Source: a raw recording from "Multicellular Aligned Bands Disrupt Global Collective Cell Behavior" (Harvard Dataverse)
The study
The authors confine primary pig aortic valve interstitial cells to circular collagen islands, nominally 400 µm across, microcontact-printed on polyacrylamide gels of about 20 kPa, and study how the cells organise and behave collectively. The cell type of this file is inferred from the paper.

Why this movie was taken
It is one of several time-lapses of untreated islands, collected to follow cells continuously; other islands were imaged only daily or with calcium depleted. The authors' file name calls this island 'completely confluent'. Grey is phase contrast. Red is the authors' overlay, inferred to be propidium iodide (nuclei of dead cells), reportedly applied at the start. Red brightness is uncalibrated and changes across the whole experiment, so fading does not show recovery or clearance. Single panel, 50 frames; no clock or scale bar. About 30 min per frame (roughly 24.5 h in all) and about 1 µm per pixel are inferred. Culture age is unknown; no stimulus is recorded. The crop follows the island; black margins are outside the camera field. Grey was normalised frame by frame; abrupt whole-frame focus or shading changes are artefacts.

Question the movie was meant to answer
How do the arrangement, movement and survival of cells on a confluent island change, if at all, over about a day?

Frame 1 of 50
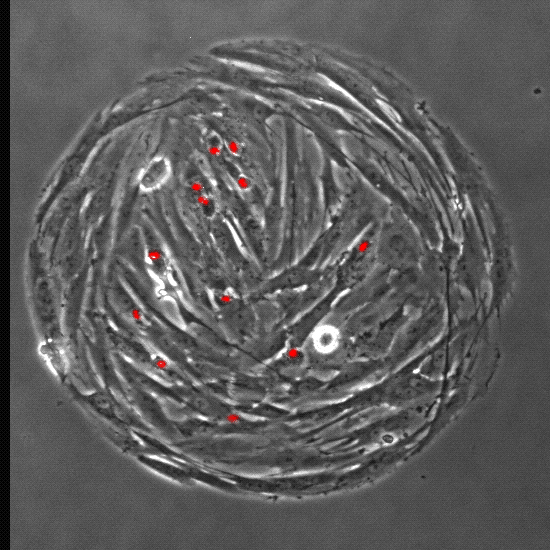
Valve interstitial cells are the fibroblast-like residents of the aortic valve. In the leaflet they maintain collagen matrix, and when activated they become contractile myofibroblasts. Here they adhere only to a printed collagen disc, presumably through integrins, and pull on the soft gel beneath with actomyosin while neighbours pull on each other through cell-cell contacts. The gel around the disc offers no adhesion, so the sheet cannot spread, and the movie asks whether alignment, movement and survival hold over a day.

The island starts already crowded and organised. Spindle-shaped cells cover it with no obvious large gaps. Those at the rim lie along the circumference in a multi-cell band, as spindle-shaped cells do at the boundaries of other small domains [PMC8767198]. Interior cells form straighter domains at different angles. These converge in a chevron near the centre and in a second, narrower fan where the upper left interior meets the band. Around each, alignment turns through half a turn, giving two comet-like defects, the number reported in other confined discs [PMC8767198]. Long dark seams bound some bundles and may mark tension or overlap, but force is not measured.

About a dozen small, compact nuclei carry the inferred propidium iodide signal, so those cells have lost membrane integrity. They lie mostly inside the outer band, several clustered. A bright, rounded cell near the centre lacks the signal; it could be dividing, detaching or dying early.

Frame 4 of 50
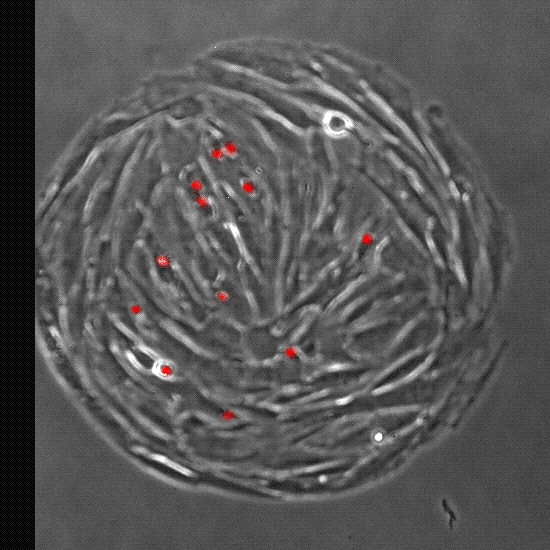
The confluent sheet holds its overall layout for roughly 1.5 hours while individual cells change shape within it. The circumferential band persists, and the interior domains still meet in a chevron. The cells above it now seem to reach further toward the centre, suggesting local elongation or sliding, although softer focus blurs the outlines and weakens the dark seams. The dead nuclei shift only slightly and in no shared direction, giving no sign of the island turning as a whole.

Rounding is brief. The unlabelled round cell near the centre, and a second one at the inner left of the band that I did not mention earlier, are both gone by the next frame. Another has appeared along the upper inner band by now. Mitotic rounding and respreading would fit this timing, but no daughters are resolved, and detachment remains possible.

The same twelve or so nuclei carry the signal, so no new death is evident. A bright, rounded body now surrounds one at the lower left, perhaps a dead cell lifting off or a neighbour rounding over it.

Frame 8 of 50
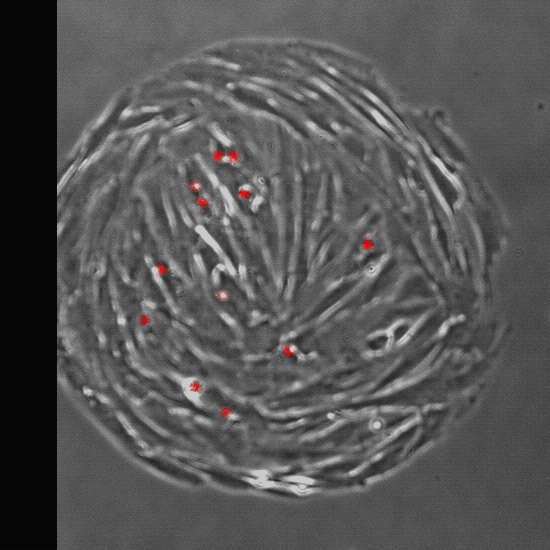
The confluent sheet is probably adding cells while keeping its layout. In the lower right interior, a cell without propidium iodide signal contracts into a smooth oval, rounds up, then becomes two joined lobes over about an hour, the best candidate yet for mitosis and cytokinesis. At the lower rim, a rounded cell is replaced by two bright bodies lying along the circumference, probably daughters separating along the band. The round cell I noted in the upper band flattens within a frame, which strengthens mitotic rounding over death there.

Movement is local. The dead nucleus at the lower left travels roughly 35 µm counterclockwise along the inner band in about two hours, its bright halo travelling with it; another farther up the band follows more modestly. The right and upper arcs of the band itself creep the same way by some 10–20 µm, while most interior dead nuclei barely move, so this is not whole-island rotation. Living neighbours probably carry a loosened dead cell.

The same twelve nuclei are labelled, so no new death is evident, and the chevron persists.

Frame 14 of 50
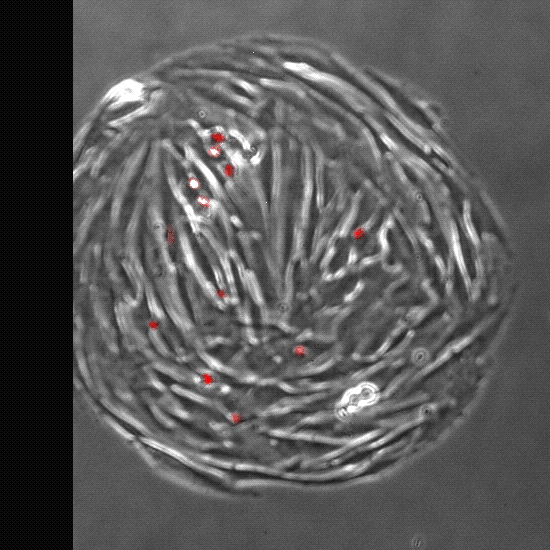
The confluent sheet goes through a busy spell of probable cell division without losing its layout, so crowding has not arrested its cells. At least eight cells round up over about three hours, in both the band and the interior. Two neighbours in the upper right band show the clearest sequence: each goes from a spindle to an outlined oval, a bright sphere, a lobed body, then flattens back among its neighbours, all within about two hours. Respreading favours mitosis over death, though daughters are not traced; another two-lobed cell is now in the lower right interior.

Rounding probably jostles the dead cells. The uppermost dead pair swivels as a cell swells beside it. A dead nucleus on the left slides roughly 35 µm along its domain and is drawn out lengthwise, perhaps sheared or engulfed by living neighbours. The lower-left one has lost its bright halo.

The same twelve nuclei are labelled and the chevron persists. However, if the dye did not remain in the medium, later deaths could go unlabelled.

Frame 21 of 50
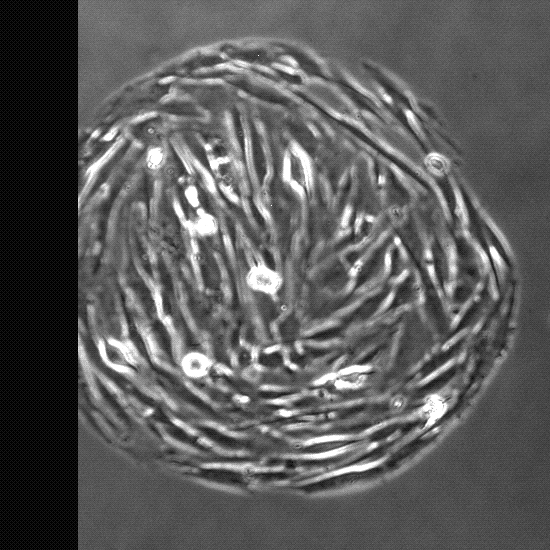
Valve interstitial cells keep rounding up in band and interior alike, so probable division continues at confluence. The clearest case is on the upper right rim, where one cell becomes a sphere and then two joined lobes within half an hour; another on the right rim later follows the same course. In the lower left interior, a ring-shaped cell turns lobed, then leaves its place as an adjacent outlined oval becomes a sphere. A cell near the chevron's tip has only just rounded, and others are outlined ovals, perhaps about to follow.

Not every bright body fits mitosis. An irregular one in the lower right band persists for at least an hour, and another sits beside former dead nuclei, so blebbing death or detachment remains possible.

The propidium iodide signal fades at all twelve sites until none shows, while bright remnants persist at some. This is not evidence of clearance, and new deaths could now go unmarked. The band and interior domains persist.

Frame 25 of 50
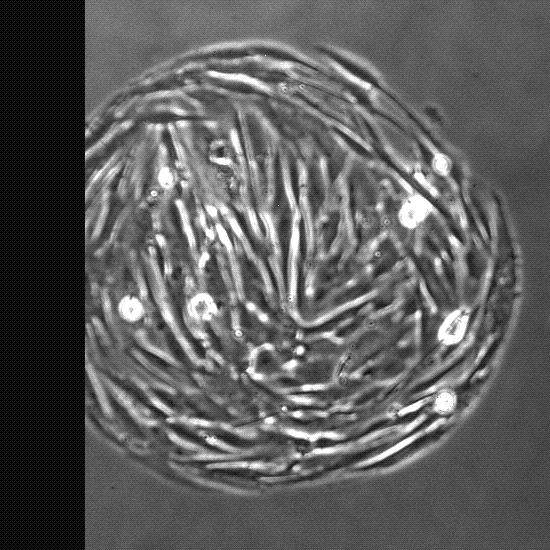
The confluent island keeps producing probable divisions, now with contrasting outcomes. The outlined oval in the upper interior becomes a sphere and flattens within about an hour, and the rounded cell near the chevron's tip also settles. The bright body beside the former dead nuclei lengthens into spindles, favouring division there over death. In the right third of the island a rim sphere, an interior sphere and a lobed cell appear almost together, and all lose their rounded outlines within a frame. A lower-rim sphere becomes bright bodies stretched along the band, then flattens, again consistent with daughters respreading along their neighbours.

Others linger. A left-interior sphere lasts at least 1.5 hours, so prolonged mitosis or loss of adhesion is possible. Three bodies, on the upper right rim, in the lower right band and at the upper left inner edge of the band, persist for two hours, the lower-right one compacting; dying or detached cells fit better. A blebbed body newly appears in the left interior; without dye signal, its fate is open.

At the chevron, a long bent border now joins two domains, suggesting cells curving across the mismatch. The band persists.

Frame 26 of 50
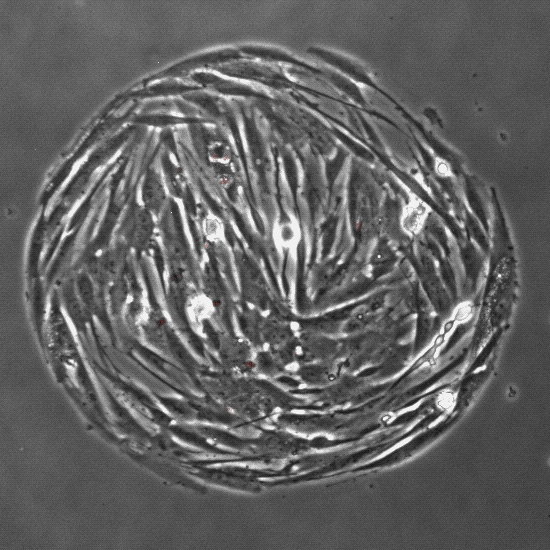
The confluent sheet keeps its architecture while individual cells take different courses. In the domain above the chevron, a spindle-shaped cell has rounded into a sphere, with tapered extensions still lying along its neighbours' axis. This fits mitotic entry with retained attachments that could guide respreading. The long-lasting left-interior sphere has given way to elongated bright bodies among spindles, which favours slow division or re-adhesion over permanent detachment, though daughters are not resolved.

Other cells look less healthy. The blebbed left-interior cell stays rounded and ragged, and an irregular body in the right band is now drawn into a beaded strand along the band. That strand is probably a dying cell fragmenting or being sheared by neighbours, although a retracting process could also bead.

Faint propidium iodide signal is visible again at several interior sites, so its earlier disappearance did not mean clearance. The abrupt reframing and refocus may hide a longer interval, so rates across it are uncertain.

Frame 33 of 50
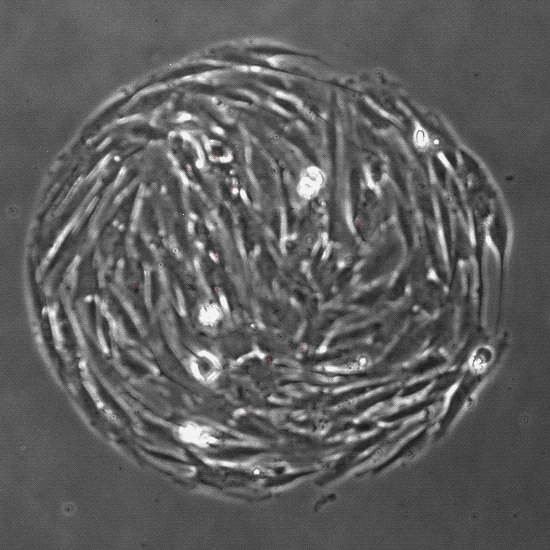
The confluent island keeps its disc and band, but its interior is being remodelled. The sharp bent border at the chevron breaks up, and spindles nearby now curve between domains. The long straight seam crossing the upper right gives way to steeper cells. Neighbours probably slide and realign as rounding cells give up and retake space, although softer focus exaggerates the loss of edges.

Probable division continues. A right-interior sphere becomes two-lobed and flattens within about an hour; one in the lower band does likewise. The sphere above the chevron stays round for at least 1.5 hours, then turns lobed and flattens, its daughters untraced.

Two lingering rounded bodies travel roughly 35–55 µm counterclockwise along the right band, where the cells themselves drift about as far. Dead nuclei in the upper and right interior barely move, while a left-interior one slides some 65 µm clockwise along its domain and partly returns. This suggests local streaming rather than whole-island rotation. The blebbed left-interior cell stays rounded for another 3.5 hours, favouring death or detachment. The beaded strand vanished within a frame, so my fragmentation reading is less secure; retraction or loss also fits.

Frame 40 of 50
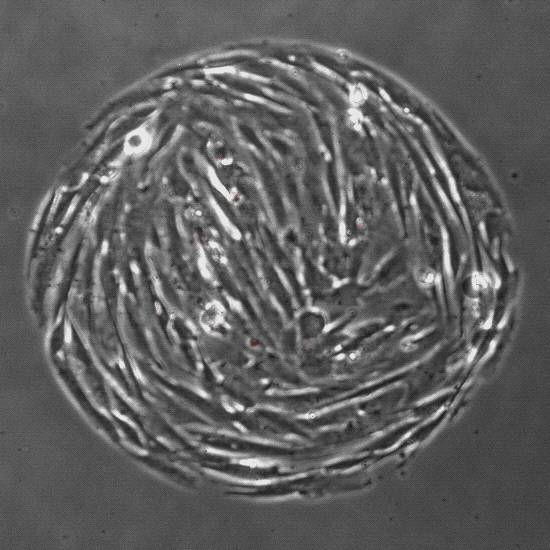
The outer band keeps flowing while its cells divide. Two lingering rounded bodies advance roughly another 75 µm counterclockwise in about 3.5 hours. The band's cells drift the same way by about 30–40 µm along the left, upper and right arcs but hardly at all along the lower arc. The bodies outrun the average band, so they are probably loosened cells carried by the faster neighbours. Dead nuclei in the upper and right interior barely move. A left-interior dead nucleus shifts with the band but a lower-central one goes the other way, which again argues against whole-island rotation.

The clearest probable division is on the right rim. A long spindle contracts into an outlined oval with a trailing process, rounds into a sphere, becomes two joined lobes lying along the circumference, then flattens, all within about two hours. That orientation would let daughters rejoin the band. A lower-right sphere likewise stretches along the rim and flattens, and a cell in the upper left band has just rounded.

The blebbed left-interior cell remains rounded, and another body in the right interior has lingered about 2.5 hours; both probably are detaching or dying. A dark, round outlined area has formed near the chevron, either a cell starting to round or a small opening.

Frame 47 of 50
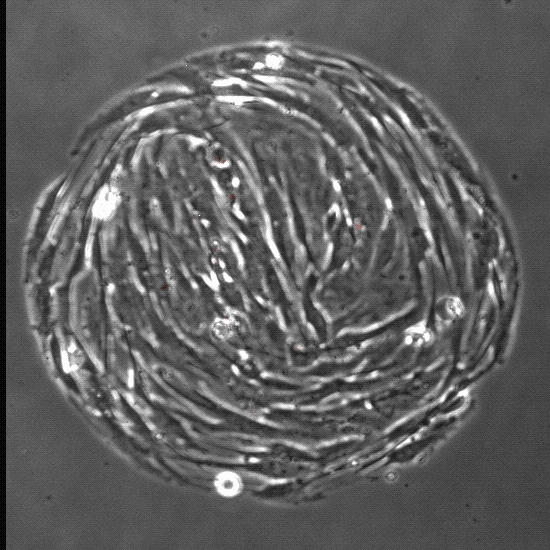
The confluent island keeps dividing, probably with several cells in mitosis at once, so a day of crowding has not stopped proliferation. The upper-left band sphere stretches into joined lobes along its neighbours and flattens within an hour. In the left interior, a spindle beside a dead nucleus swells into an outlined oval, brightens, then elongates again. Three more spheres later appear in the left and lower-right band and on the lower-left rim; all become elongated or lobed within about an hour. A cell above the left one then rounds, and a fresh sphere sits on the lower rim.

Band streaming is uneven. One lingering upper body advances counterclockwise by nearly a fifth of the island's diameter, slowing toward the end. The other slips inward off the right rim, then drifts back clockwise beside a right-interior body doing the same. Neighbouring bundles probably slide past one another.

Most dead nuclei hardly move, but the lower-central one vanishes from its place between frames. A labelled body appears roughly 95 µm away toward the lower-left rim, then is also gone, so dead remains probably detached.

The blebbed left-interior cell persists, favouring death. The dark outline at the chevron never brightens into a sphere; a narrow dark wedge now lies there, making mitotic rounding less likely.

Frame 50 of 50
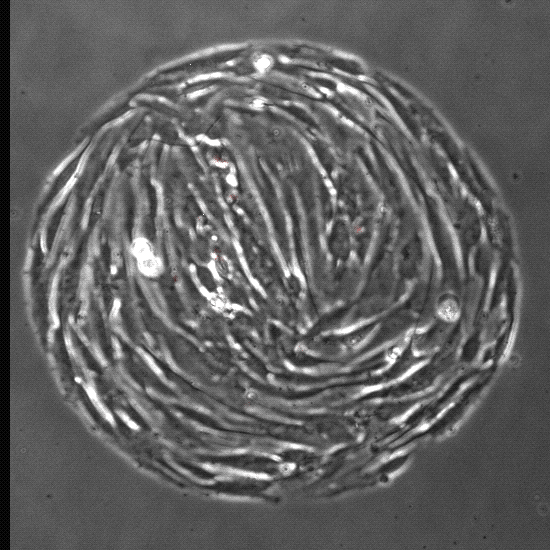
The confluent island ends the day still producing probable divisions. The lower-rim sphere becomes two joined lobes and flattens within an hour. An outlined oval in the right interior brightens into an irregular, lobed body, then also flattens. In the left interior, another oval becomes a bright two-lobed body lying along its neighbours within half an hour, probably cytokinesis, though the movie ends before daughters respread.

The long-blebbed left-interior cell loses its rounded outline and becomes a smaller, ragged cluster beside a dark, bright-edged oval. Collapse or neighbours closing over it fits better than recovery. One lingering right-interior body shrinks as it drifts about 30 µm clockwise; its partner stays put, so motion remains local.

Spindles close the dark wedge at the chevron, suggesting a brief parting between cells. Throughout, the band, the mismatched interior domains and the two defects where they meet outlast the cells' turnover and sliding, although unmarked deaths leave net cell gain unknown.

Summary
Valve interstitial cells grip a printed collagen disc bounded by non-adhesive gel. Crowded, elongated cells align with one another and with the edge, giving a circumferential band around straighter interior domains. The domains converge in a chevron near the centre and a second fan at the upper left inner edge of the band. That layout is present at 0 h and still recognisable at 24.5 h (inferred times). Within it the cells keep exchanging places. Spindles round up, become two-lobed and flatten again, often within 1–2 h, in band and interior alike. This is probably mitosis; rounded and lobed bodies, some of them lingering, are most numerous from about 7 to 16 h, and division is still visible in the last frame. The band creeps counterclockwise, most clearly along its right and upper arcs, and from about 12.5 h it carries rounded bodies along, while dead nuclei in the upper and right interior barely move. Neighbouring bundles therefore probably slide past each other. From about 12.5 to 16 h the chevron's sharp border breaks up, but a V-shaped meeting is back at nearly the same place by the end. Twelve dead nuclei are marked early; a few rounded or blebbed cells later linger for hours and probably die or detach.

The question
The movie answers it partly. Arrangement is clearest: band, mismatched domains and both convergence points persist from frame 1 to 50, while the central junction is remodelled (frames 25–50). Two other untreated islands also have a band and interior fans. Movement is local sliding and band streaming, not whole-island rotation (frames 26–40). It is not uniform: the lower arc hardly flows after frame 26, a left-interior dead nucleus shuttles along its domain (frames 26–40), and one body leaves the right rim and drifts back clockwise (frames 40–47). Survival is poorly answered. No new labelled nucleus was evident in frames 1–20, but the signal was fading, was absent in frames 21–25 and returned only faintly, so later deaths could go unmarked. Probable divisions continue throughout, but net cell number is unknown.

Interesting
1. Most dead cells stay in the sheet. Nuclei in the upper and right interior remain near their starting places after a day (frames 1, 40, 50), although a lower-central one probably detached (frames 43–45). Fibroblast-like cells may lack efficient extrusion, or matrix may hold the remains. Retention is fairly certain, the cause is not. Confocal stacks with membrane and collagen labels, and a dye kept in the medium, would test this.

2. Band divisions often seem to lie along the circumference, so neighbours may orient the spindle and let daughters preserve alignment. Confidence is moderate, because daughters were not traced. Histone and tubulin reporters would give division angles, to be compared after actomyosin inhibition.

3. The chevron and the upper left fan are comet-shaped orientation defects, the two that cells aligned to a circular edge form in other discs [PMC8767198]. At the chevron, dark openings came and went (frames 39–49). Alignment mismatch may concentrate stress and weaken contacts. The defects are clear, but the openings and their mechanics are speculative. Orientation mapping, traction microscopy and cadherin imaging across many islands would show whether gaps favour such sites.

